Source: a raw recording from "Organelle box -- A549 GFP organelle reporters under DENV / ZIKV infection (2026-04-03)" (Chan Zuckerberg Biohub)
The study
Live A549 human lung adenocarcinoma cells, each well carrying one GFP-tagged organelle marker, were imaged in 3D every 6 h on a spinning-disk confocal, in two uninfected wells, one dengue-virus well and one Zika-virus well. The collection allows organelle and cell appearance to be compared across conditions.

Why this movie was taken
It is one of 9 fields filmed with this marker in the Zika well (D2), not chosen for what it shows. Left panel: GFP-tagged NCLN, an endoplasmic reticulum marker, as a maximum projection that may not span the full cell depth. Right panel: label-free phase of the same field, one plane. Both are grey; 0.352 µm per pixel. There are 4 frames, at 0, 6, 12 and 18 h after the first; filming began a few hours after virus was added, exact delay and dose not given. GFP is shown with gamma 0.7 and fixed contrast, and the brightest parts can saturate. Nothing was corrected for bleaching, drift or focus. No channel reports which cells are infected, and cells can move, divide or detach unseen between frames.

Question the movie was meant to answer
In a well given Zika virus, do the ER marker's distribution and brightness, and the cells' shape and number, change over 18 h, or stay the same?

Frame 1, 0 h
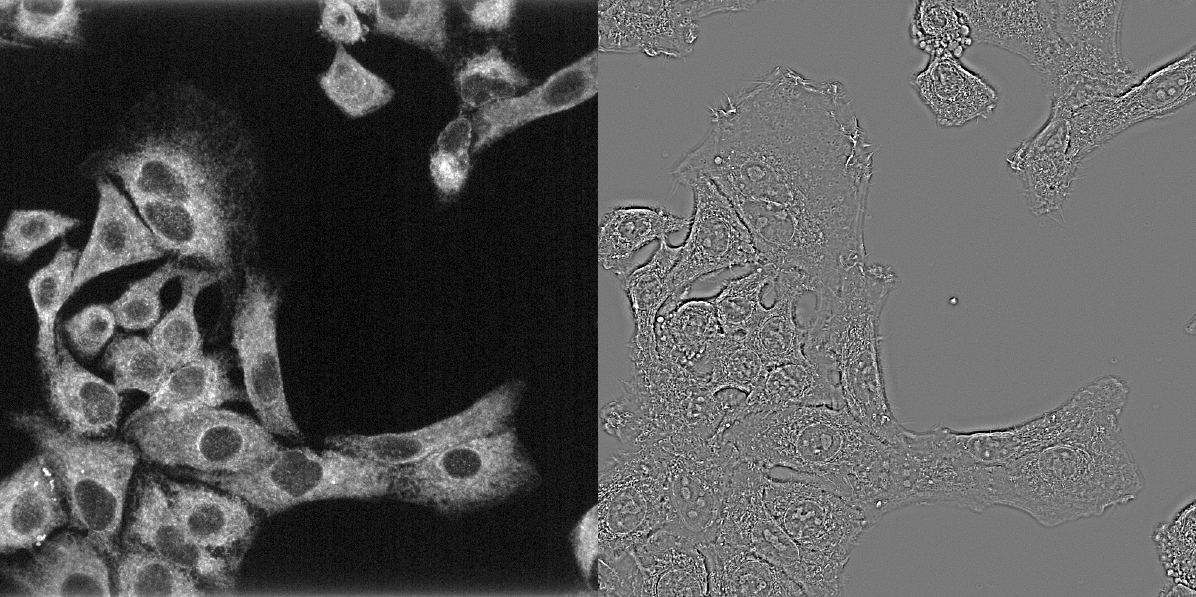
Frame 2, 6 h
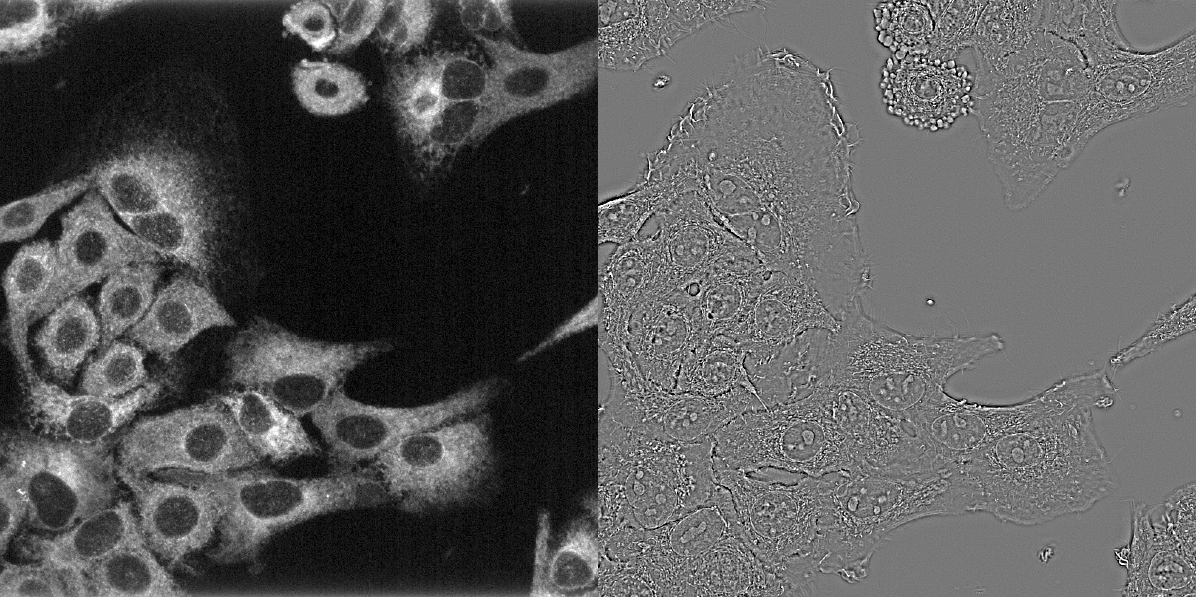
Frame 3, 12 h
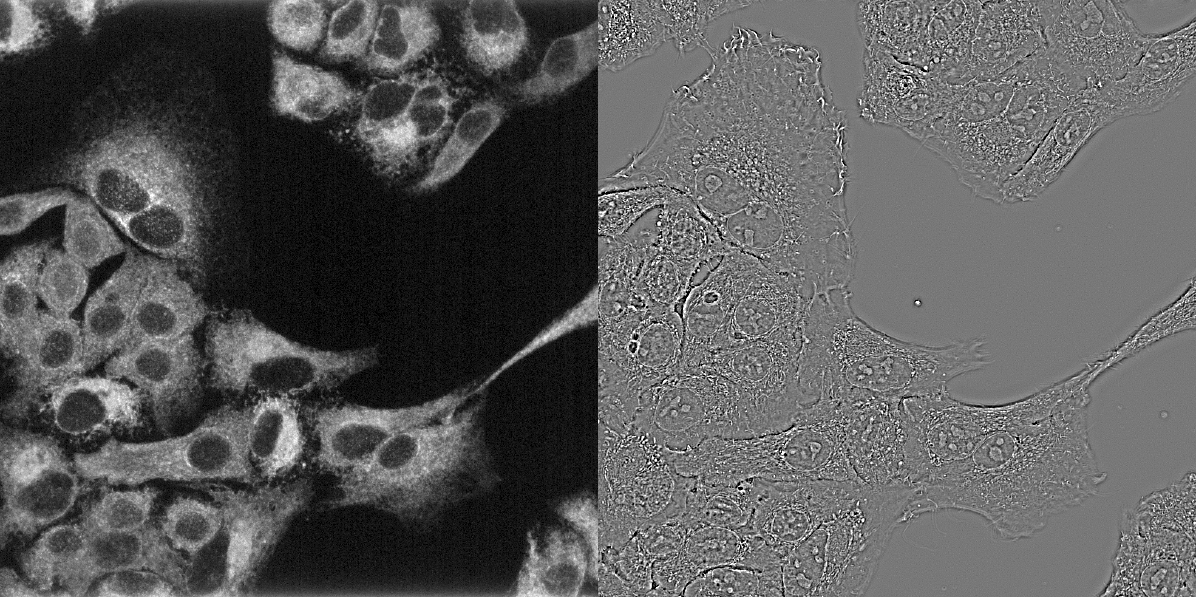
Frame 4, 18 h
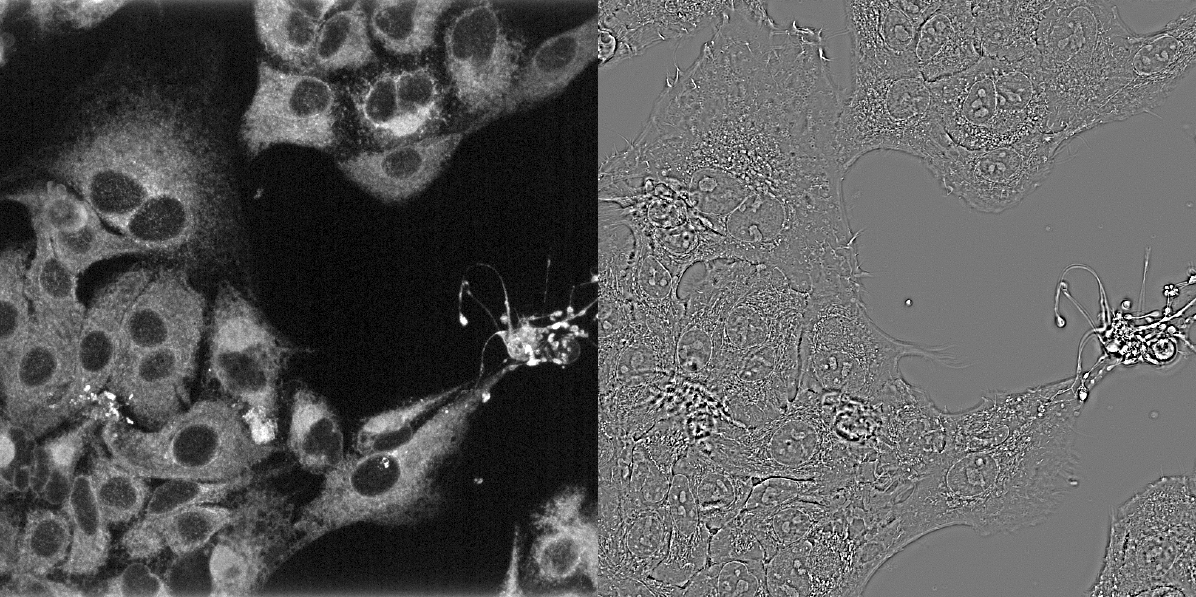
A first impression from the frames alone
Cluster of dark compartments outlined by NCLN beside a dense ER patch: lobulated nucleus or ER-derived vacuoles. Frames: at 12 h a dense patch lies against an indented nucleus. At 18 h several closely packed dark compartments bordered by thin NCLN outlines lie beside dense patches there. The notes read these as a lobulated nucleus. Inference: they could instead be swollen ER-derived vacuoles, since massive ER-derived vacuolation is a described Zika effect in other cell types, or multinucleation after failed mitosis, or several small overlapping cells. These have very different meanings.

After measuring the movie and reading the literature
Lobed nuclei beside dense ER patches
A cluster of dark compartments in a Zika-treated field is more likely the lobed or fragmented nuclei of two neighbouring cells than swollen ER bubbles, but no DNA stain was shown to test this, and a similar pair of cells is present in an untreated well.

The tests that would settle this, a DNA stain, z-sections and a viral antigen stain, cannot be run on these files, and a blinded count per cell was not done. The claim is limited to one cluster and six fields looked at by eye.

At 18 h, in the lower-left island, about six to eight NCLN-dark profiles with thin NCLN rims are packed between two bright ER patches. Phase adds that a dark boundary runs through the cluster: it reads as two cells in mirror arrangement, patches outside and compartments facing. The left cell is cut by the image edge.

Nucleus or vacuole? The largest compartment has a nuclear rim and nucleolus-like bodies, but that is 1 of about 6-8. Interiors measure 0.07-0.11 linear against 0.08-0.14 in nearby nuclei and 0.06 in a gap between cells, which fits a nucleus but does not exclude a vacuole. The right cell shows no other nucleus. Lobed or fragmented nuclei are favoured (inference, about 70%), with vacuoles for most compartments about 20%. Maximum projection may merge profiles from different depths, so their number is uncertain; it cannot explain the features also seen in single-plane phase.

Is it a Zika effect? A similar profile occurs in 2 of 3 Zika fields, all from one well, 1 of 2 uninfected fields and 0 of 1 dengue field. Uninfected2_5 holds a mirror pair with lobed nuclei, nucleolus-like bodies and ER patches as bright (0.60 and 0.68 against 0.61 and 0.62). The appearance does not need virus; its relative frequency is untested. One cell occupies the main site at 12 h, which suggests sisters of an abnormal division (about 40%), but none was filmed.

ZIKV_5 has the most striking form, a crescent nucleus at 12 h and a ring of lobes round a bright mass at about the same place at 18 h (one site, identity inferred). The nearest paper opened, PMC8699624, reports that Zika gathers ER into one juxtanuclear compartment and bends the nucleus to a bean shape; PMC5180086 reports mitotic errors and micronuclei in Zika-infected neural progenitors. Only the multi-lobed form in A549 is left, and it is not virus-specific here.

Measurements against a virus effect: fixed-threshold dense-patch area fell in all six fields and the main field ended at the uninfected level (2.3 against 2.4 and 1.3%). Area above twice the median was higher in infected fields at 18 h (5.5-9.7 against 1.1-2.7%), but the main field was lowest at 0 h and two Zika fields fell. The automatic lobe count did not discriminate.

Verdict: observation confirmed and refined to two cells; nuclear lobes favoured; virus cause not shown.

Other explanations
These overlap, so the figures need not sum to 100%.
1. ER-derived vacuoles for most compartments (about 20%). For: thin NCLN outlines; nucleoli missing in all but one compartment; interior GFP also fits a vacuole; ER vacuolation is a described Zika effect (PMC6971992). Against: the largest compartment looks nuclear; no separate intact nucleus is seen in the right cell (the left cell is cut off, so cannot be judged); a similar profile with nucleolus-like bodies occurs without virus. A mixture of one nucleus and several vacuoles is not excluded.
2. Nucleus lobed by a compact ER mass, with no division error (about 25% as the main cause). For: bright patch against a flattened nucleus at 12 h; in ZIKV_5 a crescent at 12 h and a ring of lobes at about the same place at 18 h (identity inferred); bean-shaped nuclei beside the Zika viroplasm are published. Against: equally bright patches and lobing in an uninfected field.
3. Several small overlapping cells (about 5%). Against: one clear phase boundary only. Partly right, since there are two cells.
4. Early apoptotic fragmentation (about 5%). Against: no blebbing or strong phase contrast here, unlike the debris in the same frame.

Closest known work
Nearest: PMC8699624 (opened with find). Zika condenses ER into one juxtanuclear viroplasm (23% of infected SNB19 cells at 12 h, 79% at 24 h); the nucleus is typically distorted to a concave bean shape; DENV-2 forms a similar one. Same: compact ER beside an indented nucleus. Differs: astrocytoma cells, virus markers; few mitoses seen, and those looked normal. Left as new: only multi-lobed profiles in A549, not mentioned in the passages read, and not specific to virus here.
PMC13517270 (opened): NS3 alone builds a similar compartment at the nuclear periphery; only the MR766 strain consistently formed a discrete toroid there.
PMC5180086 (opened): lagging chromosomes, multipolar spindles and micronuclei in Zika-infected neural progenitors. Same: a route to fragmented nuclei. Differs: cell type, DNA reporter.
PMC5303270 (opened): extra centriolar foci and multipolar spindles in Zika-infected HeLa and CHME-5; DENV-2 similar in HeLa.
PMC10754076 (opened with find, no match; abstract opening): live imaging of flavivirus ER clustering.
PMC6971992 (review, opened): Zika ER vacuolation, citing Monel 2017, not opened.
PMC11647624 (abstract only): vimentin at the concave side of dysmorphic cancer-cell nuclei.

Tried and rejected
1. Automatic nucleus-like segmentation with small-fragment and solidity counts: median solidity 0.78-0.85 in all six fields, and gaps and fragments called as nuclei. It does not discriminate; its null is not used. It gave no excess of small fragments in Zika fields at 18 h (36, 36, 40) over uninfected (46, 24) or dengue (30).
2. Area above 2x the frame median, 0 to 18 h: ZIKV_3 2.8 to 5.5%, ZIKV_7 9.8 to 6.0%, ZIKV_5 10.4 to 9.7%, uninfected2_5 5.7 to 2.7%, uninfected1_1 4.5 to 1.1%, DENV_4 6.3 to 7.4%. Infected fields are higher at 18 h, but at 0 h the main field is the lowest of all and only it and dengue rise.
3. Dense-patch area at a fixed threshold, 0 to 18 h: ZIKV_3 5.5 to 2.3%, ZIKV_7 7.4 to 3.2%, ZIKV_5 9.0 to 4.6%, uninfected2_5 8.4 to 2.4%, uninfected1_1 9.1 to 1.3%, DENV_4 6.5 to 4.1%. It falls in every field, and the main field ends at the uninfected level. This is against a virus-driven rise. Both measures include debris and rounded cells, and possible bleaching.
4. GFP level inside compartments cannot separate nucleus from vacuole.
No blinded count of lobed nuclei per cell was made.

